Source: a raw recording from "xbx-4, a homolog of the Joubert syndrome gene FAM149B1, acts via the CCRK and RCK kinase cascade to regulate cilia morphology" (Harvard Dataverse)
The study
The authors film GFP-tagged XBX-4, the worm homolog of the Joubert syndrome protein FAM149B1, in sensory cilia of live wild-type worms and dyf-18 mutants (DYF-18 is the worm CCRK kinase). Recordings cover amphid and AWA cilia in the head and phasmid cilia in the tail, and were made for kymographs and particle velocities.

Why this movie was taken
It is one of several wild-type phasmid recordings. All recordings were deposited, including those filed as not moving or discarded, so movement should not be assumed. Grey is GFP::XBX-4 (488 nm), expressed from the xbx-4 promoter (promoter and tag order inferred from the file name); dendrites and tissue autofluorescence may also appear. Single plane, full field, 512 x 512 px, 0.133 µm per pixel, 295 frames 0.301 s apart (0 to 88.4 s). No stimulus is recorded; age, immobilisation and body orientation are unknown. Lightly smoothed, fixed contrast with gamma 0.5 (brightest spots may clip), no bleach correction. The stack was probably motion-aligned before deposit, so shifting black borders and whole-image jumps or rotations can be artefacts.

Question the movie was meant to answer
How is GFP::XBX-4 distributed in wild-type phasmid cilia, and does any of it move along them, in which direction and how fast?

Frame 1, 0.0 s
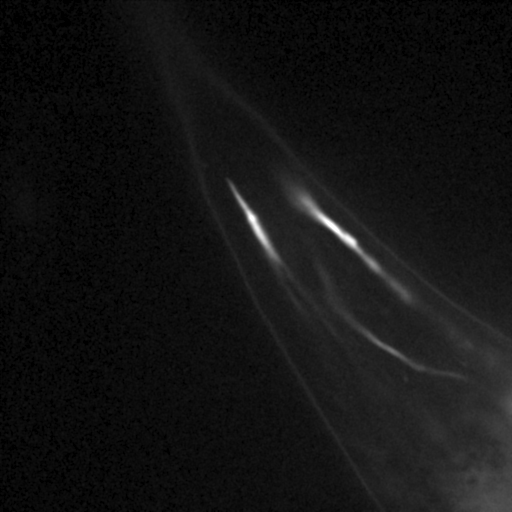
Two bundles of phasmid sensory endings are strongly loaded with GFP::XBX-4 in this tail. The body narrows toward the tail tip, and the bundles are probably the left and right phasmids. Each normally houses two neurons, PHA and PHB, whose dendrites run posteriorly from the lumbar ganglia and end in cilia within a glia-lined channel. In one bundle two faint strands, probably the paired dendrites, converge on the bright segment, which tapers to a fine end tailward, as expected for cilia. Local swellings could be ciliary bases or overlap of the two cilia, so I cannot yet place the base or transition zone. The other bundle's tailward end blurs, probably because it leaves the focal plane. The faint curved process between them is unidentified: perhaps another dendrite, or autofluorescent tissue.

Cilia make no protein of their own. In worm cilia, kinesin-II and OSM-3 carry IFT trains outward at about 0.7 µm/s in the middle segment and 1.2 µm/s in the distal segment, and dynein-2 brings them back. The recording asks whether XBX-4 rides these trains, or diffuses or stays bound; the dyf-18 comparison asks whether the CCRK kinase matters. For now, XBX-4 is enriched in or near the cilia over the dendrites; one frame cannot show transport.

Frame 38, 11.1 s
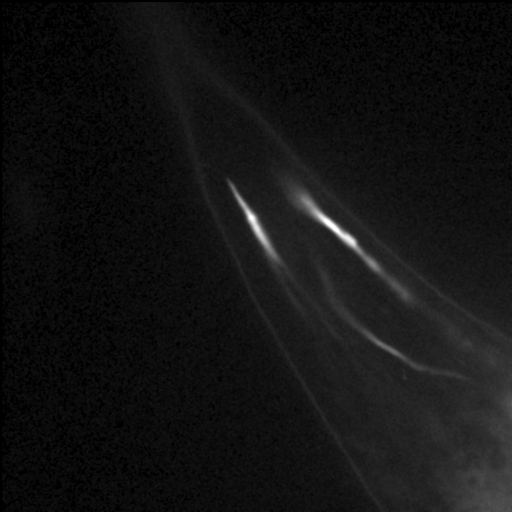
The phasmid endings hold their XBX-4 distribution nearly constant over these 11 s. The bright stretches, their local swellings and the tapered tailward end stay in place. They dim by about 5 to 12%, slightly more on the dendrite side of both bundles, which is probably bleaching or a small focus change rather than protein leaving.

Along the sharp-tipped bundle, no bright train crosses the tip segment in either direction; one carrying about a tenth of the local signal at 0.5 to 1 µm/s should have stood out. In the first 4 s one faint patch, about 5% above its surroundings, slips roughly 1 µm toward the tip at about 0.3 µm/s. That is slower than IFT in the main shaft and close to the noise, so it is at most a hint of movement. Weaker trains, or balanced outward and return traffic over a large bound or diffusing pool, would leave the average profile unchanged.

One refinement: the bright stretches measure roughly 13 and 20 µm, longer than a typical worm cilium (about 7 µm, PMC9300729), so they probably include distal dendrite or staggered cilia. XBX-4 enrichment therefore cannot be assigned to the cilium alone.

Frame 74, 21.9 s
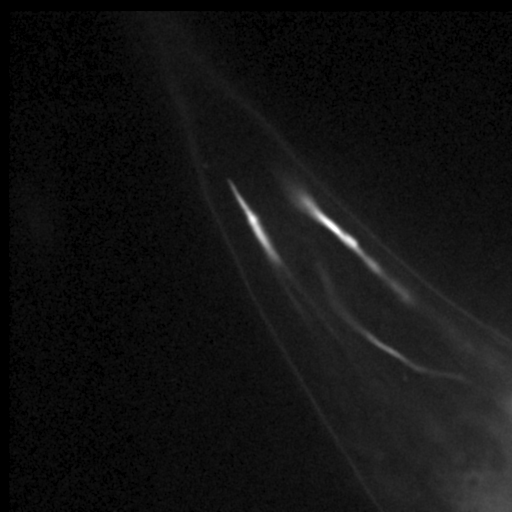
The phasmid endings still hold XBX-4 in the same places, with no net redistribution along either bundle over these 11 s. The local swellings have now stayed put for about 22 s, whereas a train at 0.7 µm/s would have covered some 15 µm. They are therefore not single IFT trains in transit. They more likely mark a locally retained pool, a thicker compartment such as a ciliary base, or overlap of the two neurons' endings. A fixed swelling could still exchange molecules continuously, because steady brightness does not show how long each XBX-4 molecule stays.

I still see no particle travelling toward the tip or back, though faint trains could be hidden by the bright pool. The worm or stage probably drifted slightly and the alignment compensated, as the growing blank borders suggest, so the small changes in the faint dendrite-like strands and the body outline are not evidence of transport.

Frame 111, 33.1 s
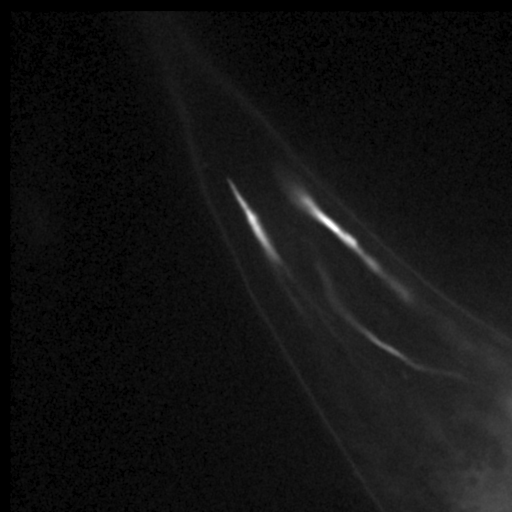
The phasmid endings keep their XBX-4 swellings in place, but brightness shifts along each bundle. From about 27 s the tailward stretch of the longer bundle brightens by about 13% while its swelling and dendrite side fade by about 14 to 20%. In the sharp-tipped bundle the dendrite side fades by about a fifth and the tip segment changes little. This could look like XBX-4 moving tailward, but the unidentified curved process also fades at its trunkward end and holds steady at its tailward end. A slight tilt or focus change of the whole tail explains all three better than transport, which would not be expected to act on all of them together.

The swellings themselves have shifted by no more than a few tenths of a micrometre along the bundle in 33 s, so even slow creep above roughly 0.02 µm/s is unlikely. This favours a structurally fixed site of accumulation, such as a ciliary base or overlapping endings, over a slowly advancing packet.

At 0.7 to 1.2 µm/s an IFT train would advance 0.2 to 0.4 µm per recorded frame, slow enough to follow. No strong train crosses the sharp tip segment in this interval; weak traffic under the pool remains possible.

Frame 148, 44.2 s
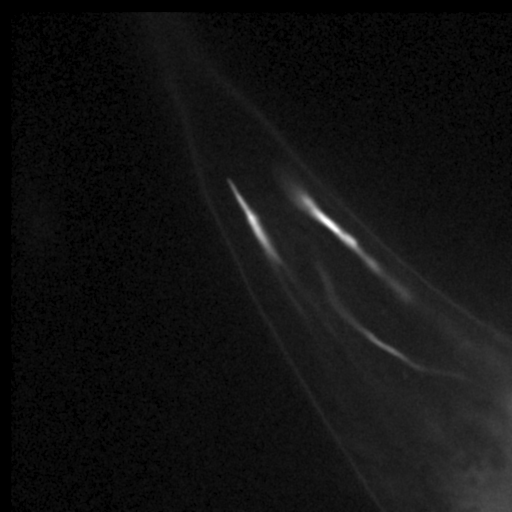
The phasmid endings keep every XBX-4 swelling where it was, but the brightness gradient along them steepens further. In the longer bundle the swelling has fallen from about 0.9 to 0.6 of the brightest point since the start, while the tailward stretch has gained about a fifth; the dendrite side of the sharp-tipped bundle fades too. The curved process fades at its trunkward end in step with them, so a continuing tilt of the tail, on top of bleaching, is the likely cause rather than XBX-4 flowing tailward. I can follow no particle in either direction.

The fixed positions bear on diffusion. A soluble protein with a diffusion coefficient near 1 µm²/s (an assumed value) would spread over a micrometre in about a second, so a concentrated patch of free XBX-4 should have flattened long ago. A slow, membrane-like molecule is different: at the roughly 0.03 µm²/s measured for the channel OCR-2 in phasmid cilia (PMC9300729) it would spread only about 1.6 µm in 44 s. Binding, slow diffusion or continual resupply could each maintain the swellings, or they are simply places with more volume, such as a wider ciliary base or overlapping PHA and PHB endings. Without a volume or membrane marker these remain indistinguishable.

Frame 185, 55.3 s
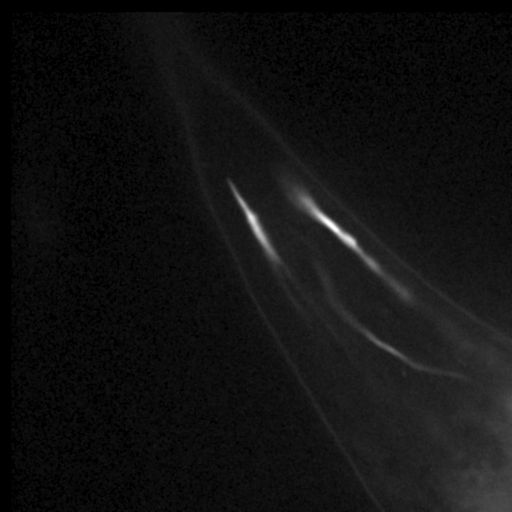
The phasmid endings keep their XBX-4 swellings in place, but at 50 s the brightness along them changes abruptly within one 0.3 s frame. The swelling and dendrite side of the longer bundle jump up by about a third and its tailward stretch drops by about a quarter; the sharp-tipped bundle and the curved process change the same way at the same moment. No motor or diffusion could move XBX-4 over many micrometres that fast, so the tail or focus probably shifted. The jump also undoes most of the gradual fading on the dendrite side, showing that much of that loss was focus rather than XBX-4 leaving. I can follow no train tailward or back.

The fixed swellings give a rough test of where the cilia begin. In the sharp-tipped bundle, the main swelling lies about 6 µm from the tip, not far short of a typical cilium's length, so it could lie near a ciliary base or in the wide first part of the cilium, with the fluorescence beyond it in distal dendrite. The longer bundle is brightest a similar distance, about 5 to 6 µm, from its blurred end, with a second swelling about 9 to 10 µm from it. The blur makes that end uncertain. The extra swelling could come from staggered PHA and PHB endings. A transition-zone marker would be needed to decide.

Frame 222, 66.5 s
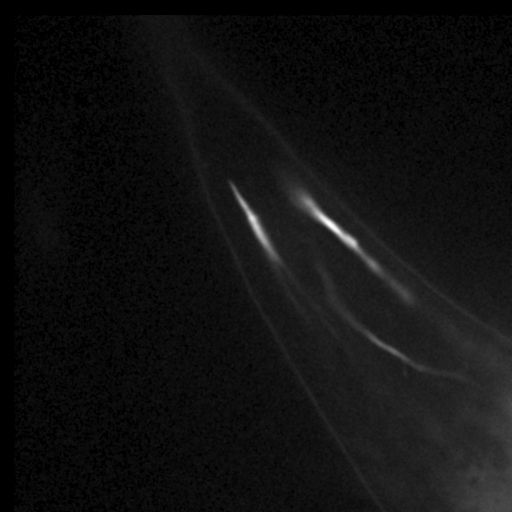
The phasmid endings hold their XBX-4 swellings in place, and the slow change of gradient resumes: the longer bundle's swelling loses about 15% while its tailward stretch hardly changes. As this again runs in parallel with the other bundle and the curved process, tilt plus bleaching explains it better than transport. I can follow no train in either direction.

The sharp tip limits a large standing accumulation. If XBX-4 were delivered outward faster than it returned, it should have built up at the tip, yet the end tapers with no bright cap. In cultured cells lacking CCRK, the kinase that DYF-18 corresponds to, IFT proteins over-accumulate at ciliary tips (PMC8500422), so a clear tip is what efficient turnaround would look like in wild type. This movie follows XBX-4 rather than IFT proteins, however, and an unstimulated cilium has probably reached its steady state long before filming. Matched outward and return traffic, slow diffusion, or a mostly retained pool all remain possible.

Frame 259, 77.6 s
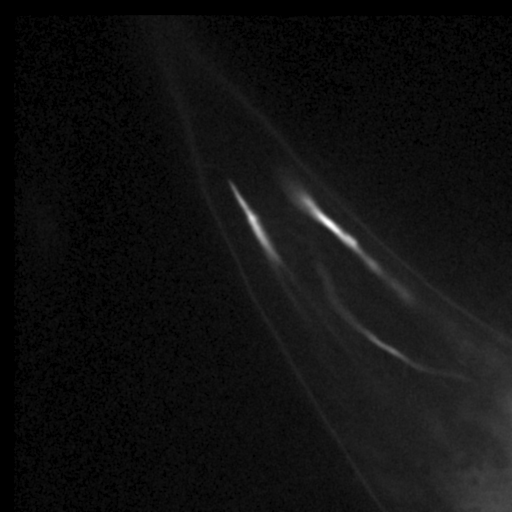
The phasmid endings show no large redistribution of XBX-4 to 78 s: the swellings, the dendrite-side stretches and the sharp tip all keep their places. The one possible sign of movement is in the tip segment of the sharp-tipped bundle. From about 69 s a faint patch, about 4% above its surroundings, drifts tailward at about 0.2 µm/s, from roughly 4.5 to 3 µm short of the tip. It is much slower than the 0.7 to 1.2 µm/s of IFT in the ciliary shaft. It could be a slowly moving cluster, perhaps membrane-associated, or a focus ripple where the two cilia run side by side. It is too weak to call transport, and no return movement accompanies it.

The unidentified curved process stays put while a tiny spur near its trunkward end fades. The dendrite side of both bundles dims with it, so this is probably tilt or focus, since no bright patch moves along the process.

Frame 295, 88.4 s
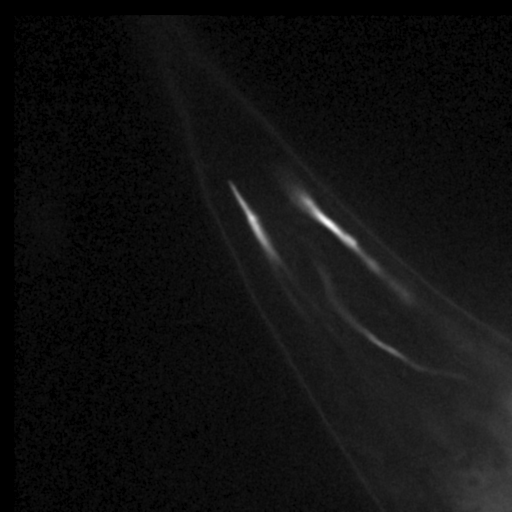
The phasmid endings finish the recording with every XBX-4 swelling still in place and the sharp tip still tapered, and I can follow no train toward the tip or back. The dendrite side of both bundles is about a tenth fainter than 11 s earlier, which fits bleaching plus the continuing tilt.

Over 88 s, then, the movie shows XBX-4 concentrated in fixed stretches of the phasmid endings, probably cilia plus distal dendrite, with much less in the strands leading to them. The dendrite side of the bundles ends at about half its starting brightness and the tailward parts near their original level, but the abrupt partial recovery at 50 s shows that focus makes up much of this difference. Followed frame by frame, the sharp tip segment carries no train holding as much as a tenth of the local signal at 0.5 to 1 µm/s. Two faint, slow tailward patches at 0.2 to 0.3 µm/s are the only hints of movement, and they are too weak to give a reliable speed. The visible pool is probably mostly retained, slowly diffusing or in balanced exchange. Bleaching a short ciliary segment and watching recovery would measure turnover, which the dimming here cannot. What dyf-18 changes needs the mutant recordings.

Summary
Phasmid neurons receive ciliary proteins from the cell body through the dendrite. In worm cilia, kinesin-2 motors carry IFT trains outward and dynein-2 returns them. Proteins can also diffuse or bind in place, so a steady profile may hide continuous exchange.

At 0.0 s, GFP::XBX-4 is concentrated in two bundles, probably the left and right phasmid endings. The bright stretches, roughly 13 and 20 µm long, probably include cilia plus distal dendrite, since worm cilia are about 7 µm long (PMC9300729); fainter strands lead toward the trunk. Each bundle has local swellings. One narrows to a sharp tailward tip, while the other's tailward end is blurred by focus.

From 0 to 88.4 s the swellings and sharp tip keep their places. Brightness does shift along the bundles: the dendrite side fades to about half while the tailward parts change little. From about 27 to 50 s this gradient steepens in both bundles and in the curved process between them, and at 50 s it largely reverses within a single frame. That speed and synchrony point to tilt or focus plus bleaching, not to XBX-4 flowing tailward. Early clipping could also hide losses in the brightest parts. The endings are probably in steady state, with XBX-4 mostly retained, slowly diffusing or in balanced exchange.

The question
Partly answered. Distribution is fairly clear at 0.0, 44.2 and 88.4 s: XBX-4 is enriched along both phasmid endings, scarcer in the leading strands, and forms no bright cap at the one sharp tip. How much lies within the cilium is unresolved, because no base or transition-zone marker is present.

Movement is limited rather than settled. Followed frame by frame, the tip segment of the sharp-tipped bundle shows no train in either direction that carries about a tenth of the local signal at 0.5 to 1 µm/s, a strength that would have been detected. Weaker traffic is not excluded, and the blurred end of the other bundle is a poorer test. Two faint patches, 4 to 5% above their surroundings, drift tailward by 1 to 2 µm at about 0.2 to 0.3 µm/s, at 0 to 4 s and about 69 to 79 s. Across the whole movie movement is not clearly biased in either direction, so these are hints and not a measured velocity.

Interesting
1. The main swelling lies about 5 to 6 µm from the sharp tip, and two other wild-type tails have one at a similar distance. The longer bundle here is also brightest about 5 to 6 µm from its blurred end, with an extra swelling at about 9 to 10 µm. A repeated position suggests a ciliary landmark, such as the base or the wide first part of the cilium; the extra swelling could be a staggered PHA or PHB ending. The blurred end limits confidence. A transition-zone marker with single-neuron labelling in z-stacks would test this.

2. A curved process, at least 20 µm long, persists between the bundles, and a similar one appears in another wild-type tail. It could be the dendrite of PQR, which runs to the left phasmid region and whose cilium projects into the body cavity (PMC3176756). Mutants lacking xbx-4 show social feeding consistent with AQR and PQR defects (PMC13126320). Confidence is low to moderate, because autofluorescence is possible. A PQR marker and an untagged control would decide.

3. The longer bundle steps down about fivefold in brightness, over about 2 µm, just on the dendrite side of its second swelling, and the edge stays within about 0.1 µm throughout. This could reflect a retention boundary or simply a change in volume or neurite number. The step is clear, but the cause is not. A membrane or soluble volume marker would allow ratio imaging, and local photobleaching on each side would test exchange.

